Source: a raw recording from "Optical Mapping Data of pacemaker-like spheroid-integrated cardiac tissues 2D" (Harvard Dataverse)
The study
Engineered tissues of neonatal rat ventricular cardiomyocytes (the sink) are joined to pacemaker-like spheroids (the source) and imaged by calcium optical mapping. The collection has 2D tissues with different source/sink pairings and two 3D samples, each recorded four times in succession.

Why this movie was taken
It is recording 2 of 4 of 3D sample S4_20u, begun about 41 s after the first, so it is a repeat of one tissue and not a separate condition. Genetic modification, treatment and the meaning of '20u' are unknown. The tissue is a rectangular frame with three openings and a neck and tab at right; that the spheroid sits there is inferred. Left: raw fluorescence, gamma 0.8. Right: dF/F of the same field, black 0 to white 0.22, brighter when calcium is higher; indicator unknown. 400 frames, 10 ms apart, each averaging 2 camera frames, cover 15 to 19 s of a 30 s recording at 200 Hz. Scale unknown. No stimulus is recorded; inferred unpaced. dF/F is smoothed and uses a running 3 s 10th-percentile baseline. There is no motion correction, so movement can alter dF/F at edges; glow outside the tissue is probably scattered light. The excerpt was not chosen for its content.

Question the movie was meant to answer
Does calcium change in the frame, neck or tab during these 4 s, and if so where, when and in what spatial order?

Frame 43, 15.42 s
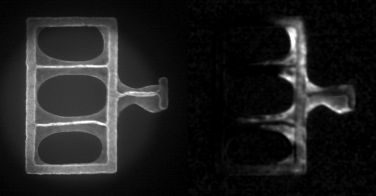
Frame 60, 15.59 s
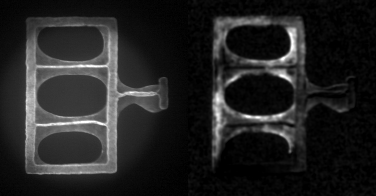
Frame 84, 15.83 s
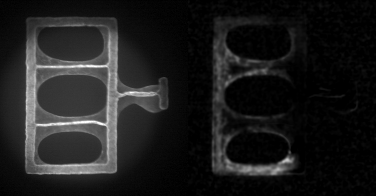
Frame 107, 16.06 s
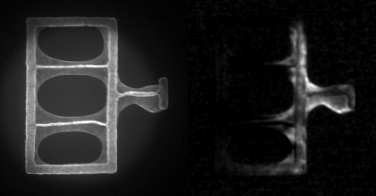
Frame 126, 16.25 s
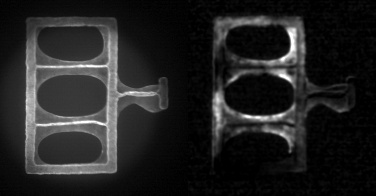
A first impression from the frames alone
The corner nearest the neck fires last in every complete beat, possibly because each beat sets up the next beat's detour. Seen: the corner fires 0.6-0.75 s after each neck onset, always from beneath the third opening and never by the short strut from the neck. When the neck wave arrives, the lower strut has just been excited by the older wave. Established: late concealed invasion of a pathway can leave it refractory to the next beat and so perpetuate functional block, called linking. Inference: the route may depend on history. The tissue could have two stable activation patterns at the same rate, short-route and long-route. A permanent conduction defect is the rival explanation.

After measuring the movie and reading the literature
Old and new heartbeats collide beside the neck
In one lab-grown heart-muscle frame, each beat reached the nearby lower corner only after going the long way round, then climbed the short side and met the next beat coming down; one early exception in 23 corner firings shows the timing is not absolute, and why the short way is not used remains untested.

What cannot be tested comes first: no recording excerpt contains a rest, a long pause or a stimulus, so whether the detour depends on history is open.

The neck fires every 0.65-0.69 s and drives the frame. In 19 of 19 complete beats with a clean neck onset, over four recordings of one tissue, the nearby lower corner fires 618-636 ms later, after the bottom rail. The first reader's route is right. But the corner is not last: the old wave climbs the short strut and reaches its upper part 150-185 ms later.

There it meets the next beat. The test is which end sets the time at each height. Over 22 regular beats, tissue above the lower-crossbar junction follows the neck (slope on corner phase near 0), tissue at y128 and below follows the old corner wave (0.80-0.97), and the switch occurs at y119-125; raw fluorescence agrees. In the one early cycle the strut is 71-87 ms early and the rail above is unchanged. So two successive beats collide in the short limb. That supports the idea that one beat occupies the path of the next, but as collision, without needing visible block.

Several results are awkward. The meeting line moves only about 2 px though corner phase changes by 50 ms between recordings. Between recordings the strut's slopes fall to 0.34-0.84, as corner-to-strut time shortens from about 185 to 150 ms. Neck-to-corner delay lengthens by about 15 ms. A thin inner strand of the neck wave dies at one place, and failed again in the 1 beat where tissue ahead had roughly 85 ms more recovery; this favours a fixed defect there.

'Always' is also too strong. Of 23 corner firings, 1 was early, not behind the bottom wave, with neck and left side on schedule. Its cause is cut off by the window. The next beat had the usual delay.

Could processing have made this? Raw and dF/F agree on order and slopes. Averaging two camera frames (10 ms) and 1 px smoothing, plus scattered light, blur the junction by a few px but cannot create opposite driving ends. My beat-averaged map is not the evidence; per-beat times are. Excerpting to 4 s does hide the start and any switch of pattern, and truncates one onset.

The record reports none of this and no source paper was found. The nearest opened paper is clinical linking; entrainment collisions are also well known. What remains new is a direct image in one engineered tissue. A fixed one-way defect (about 45%) is at least as likely as true bistability (about 30%).

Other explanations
(a) Permanent downward one-way defect (geometry, poor coupling, fold beside the strand): about 45%, compatible with the collision. For: the strand ends at the same place and point (d) above; the near-stationary meeting line at a junction. Against: upward conduction through the strut in every beat excludes only two-way block. Untested otherwise.
(b) A loop around the third opening drives the neck: about 5%. Against: gap from corner to neck varies with the neck cycle; within-recording gap-versus-cycle slopes are 0.82, 1.11, 1.11 (n=5 each). Recording 4 gives 0.04, but only because its first neck onset is cut by the window edge; its other four beats fit. A latent loop entrained by the neck is not excluded.
(c) Motion, scatter, smoothing or baseline: under 5% for the order and the collision; scatter and smoothing do blur the junction, so its position is good only to a few px.
(d) A focus at the corner in every beat: about 5%; the bottom wave leads into it with fixed delay in 19 of 19 beats. For the single early event, a local focus, breakthrough along the inner strand or a hidden path cannot be separated.
(e) A long neck pause caused the early event: rejected by normal neck, rail and left-side tails.

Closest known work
Nearest opened: PMC3691390, clinical bundle-branch block maintained by delayed concealed activation from the far side, 'linking'. Same: the late wave of one beat occupies a pathway from its far end before the next beat arrives. Differs: two patients, electrograms; here the meeting of two beats is imaged, in engineered tissue, with no onset or termination seen.
PMC2231607 (passages opened): entrainment, collision of the new antidromic wave with the previous beat's orthodromic wave. Same collision of beat n with n-1. Differs: here no reentry is shown.
PMC6864514 (passages opened): TBX18 spheroids driving neonatal rat ventricular tissue, calcium mapping, source-sink mismatch, some control reentry. No such detour in the passages read.
PMC10604593 (passages opened): review of reentry and one-way block in engineered tissue. No such detour in the passages read.
PMC5874259 not opened (abstract only): source-sink block, relevant to rival (a).
What is left as new: a direct image, in one pacemaker-driven branched tissue, of successive beats colliding in the short limb.

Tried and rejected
A long neck pause behind the early corner: rejected. Loop driving the neck: disfavoured. Straight-line intersection for the collision site gave y126.5-129 with no clear trend and disagreed with latest activation at y120-122; conduction is non-uniform, so per-position slopes replaced it. My earlier statement that the meeting point shifts as predicted is withdrawn to 'barely moves'. Tail-based reconstruction before recording 1's window shows 20-45% residual calcium in the bottom right and suggests an earlier irregular beat; rough, not used as proof. The first automatic onsets at window edges (recording 4 neck at 20 ms) are unreliable and excluded.

